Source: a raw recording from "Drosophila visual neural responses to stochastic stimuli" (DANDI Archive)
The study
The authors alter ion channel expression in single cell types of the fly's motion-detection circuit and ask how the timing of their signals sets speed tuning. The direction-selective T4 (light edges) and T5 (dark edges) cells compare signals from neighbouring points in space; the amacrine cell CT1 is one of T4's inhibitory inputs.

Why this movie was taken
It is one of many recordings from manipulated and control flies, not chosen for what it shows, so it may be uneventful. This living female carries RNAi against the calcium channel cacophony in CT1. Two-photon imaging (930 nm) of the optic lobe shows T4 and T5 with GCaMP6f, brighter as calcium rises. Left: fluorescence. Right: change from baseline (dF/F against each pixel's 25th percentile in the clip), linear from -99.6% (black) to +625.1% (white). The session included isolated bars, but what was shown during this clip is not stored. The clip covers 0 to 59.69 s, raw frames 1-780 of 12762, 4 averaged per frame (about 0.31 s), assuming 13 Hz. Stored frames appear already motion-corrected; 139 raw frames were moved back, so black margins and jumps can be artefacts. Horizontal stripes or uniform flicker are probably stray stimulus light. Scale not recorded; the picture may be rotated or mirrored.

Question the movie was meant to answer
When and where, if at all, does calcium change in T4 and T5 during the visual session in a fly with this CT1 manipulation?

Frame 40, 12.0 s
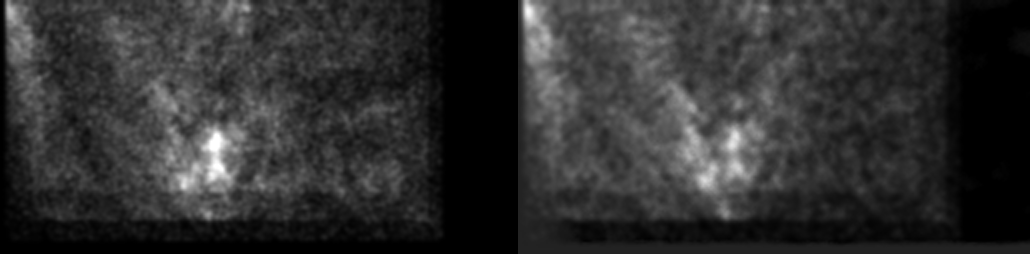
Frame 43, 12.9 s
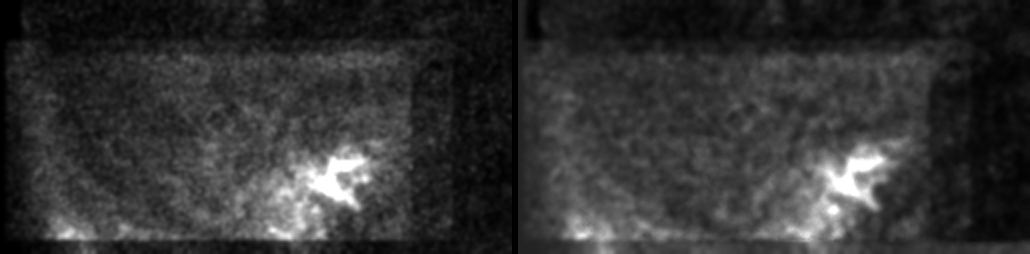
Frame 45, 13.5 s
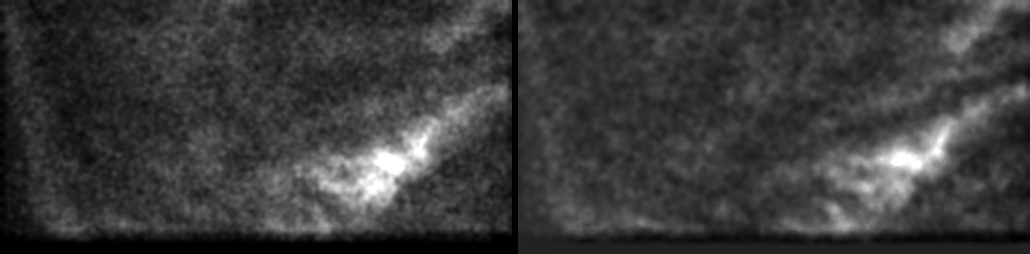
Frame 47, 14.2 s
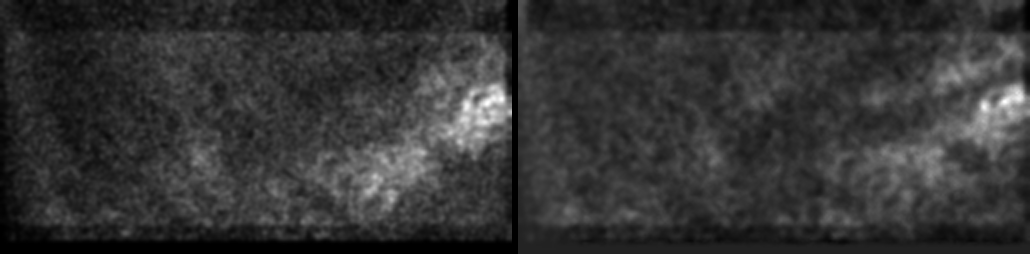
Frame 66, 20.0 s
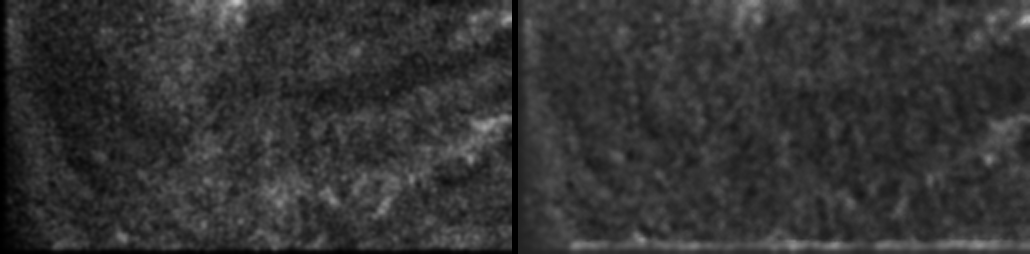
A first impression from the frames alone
The curved strip is swept in waves 1 and 3 but not visibly in waves 2 and 4, as a T4-only dendritic layer would be. Seen: the strip lights from its upper to its lower end at 12.0-12.9 s and from its lower to its upper end at 34.2-35.4 s. The same region stays dark at 25.5-27.1 s and at 45.8-47.1 s, although the bands respond strongly. Inference: if waves 1 and 3 are light edges, this selectivity would identify the strip as medulla layer 10 (T4 dendrites) and not lobula layer 1 (T5 dendrites). The notes left that choice open. The shifted margin at 20.9-23.7 s and at 45.5 s hides part of the strip, so an early response in waves 2 and 4 could have been missed.

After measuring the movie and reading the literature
Edge strip responds mainly to light edges
In four of the six flies examined (the other two could not be tested), a strip at the edge of the imaged brain region lights up strongly when the screen turns bright but only weakly when it turns dark, as expected of the layer where light-edge motion cells collect their inputs.

First, what could not be tested. There is no stimulus record, counterstain or T4-only line, and no clean T5 layer with the opposite preference was found. The name given to the strip is therefore an inference.

T4 cells collect inputs in the innermost medulla layer and T5 cells in the lobula; both send axons to the lobula plate (PMC7069908, PMC5582866). With one indicator in both, the lobula plate should respond to light and dark edges, and each dendritic layer mainly to one. The first reader proposed that the strip is the T4 layer, without knowing the edge polarity.

The observation holds. The strip reaches 2.40 and 2.04 dF/F in waves 1 and 3 and 0.41 and 0.32 in waves 2 and 4; the bands respond in all four. None of 200 band patches was as selective. Activity travels down the strip in wave 1 and up it in wave 3, so both directions of travel drive it. "Dark" in waves 2 and 4 is too strong: the lowest quarter reaches 0.80 in wave 2, and the strip is also raised between waves.

Processing could have produced this, because frames were shifted, cropped and averaged and the shifts coincide with waves. The expected response frames are nevertheless in view, apart from a possible onset at frame 78, and a shift-tolerant search agrees. Subtracting dim-tissue signal shrinks the peaks to 1.46, 0.20, 1.02 and 0.07 but leaves the selectivity.

Leaked screen light supplies the polarity. A tissue-free corner of other3 brightens in waves 1 and 3 and dims in waves 2 and 4. The dimmest tissue steps the same way in six of six movies, though it may contain some calcium signal.

The selectivity repeats in three of five other movies, giving four of four scorable: three CT1 knockdown flies and one slo control. The control is the weakest case, because its wave 1 overlaps an earlier response and its sweep order does not reverse cleanly. Two movies could not be scored; one of them has a wave 4 value of 0.94 in one measurement. In three flies, fibres run from the strip side towards the bands, as T4 axons would.

I put the T4-layer reading at about 90%. Since a control shows the same preference, CT1 knockdown is not needed to explain it. The biology is known: T4 selectivity for light edges was shown in 2013 (reviewed in PMC7069908), and edge polarity is used to separate T4 from T5 (PMC13211874). The source paper could not be opened. What remains is practical: leaked light can date and sign the edges in these clips.

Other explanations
1. Cropping, motion correction or frame averaging. About 2%. The display was made by moving raw frames back, averaging 4 and using a 25th-percentile baseline. Shifts coincide with waves in the main movie, so this was checked: response frames are in view, a shift-tolerant search agrees, the left fluorescence panel, with no percentile baseline, was used throughout, and other2, whose caption lists no moved frames, shows the same.

2. Stray screen light alone. About 2%. It explains part of the sustained step, but subtracting dim-tissue signal leaves 1.46, 0.20, 1.02, 0.07, and the strip signal is brief and travels.

3. Lobula layer 1 with waves 1 and 3 dark. About 2%. The light steps contradict it.

4. Direction selectivity, not polarity. About 1%. Opposite sweeps both drive the strip.

5. Other T4 processes or out-of-plane signal at the medulla edge. About 3%. Not excluded by anatomy.

A separate question is CT1 knockdown as the cause of the polarity difference. One genetic control, other4, shows it too, so knockdown is not required; a change in its size cannot be tested with these numbers.

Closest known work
Nearest opened: PMC7069908 (review; passages read). Same: reports Maisak et al. 2013, in which T4 responds to moving light edges with little or no response to dark ones and T5 the reverse; states that T4 links medulla layer 10, and T5 the posterior lobula, to the lobula plate. Differs: T4-only and T5-only lines, where these movies use one mixed line.

PMC5582866 (passages read). Same: T4 dendrites in the most proximal medulla layer, selective for brightness increments. Differs: stimuli and aim.

PMC13211874 (passages read). Same: GCaMP6f in T4/T5, with moving light and dark edges used to tell them apart. Differs: lobula plate axon terminals, not the dendritic layer.

PMC9474608: could not be opened.

Left as new: nothing biological. Only a practical point, that leaked light gives the edge polarity of these clips.

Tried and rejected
- Cropping: margins measured per frame. The detector missed the dark left part of frame 149, seen by eye in a check. Rejected for the response frames.
- Misregistration: +/-24 px search. Unchanged.
- Stray light: dim-tissue subtraction. Peaks shrink, selectivity remains; in other3 wave 2 rises from 0.34 to 0.51.
- Chance: 200 random band patches per movie. None matched the strip. Patches overlap, so this is a comparison and not a p value.
- A layer active only in waves 2 and 4: not found.
- Sweep reversal in other4: not clean, and its wave 1 overlaps an earlier response.
- Outside-tissue corners of the main movie, other2 and other4 are noisy or contain tissue glow; the other3 corner is the cleanest.

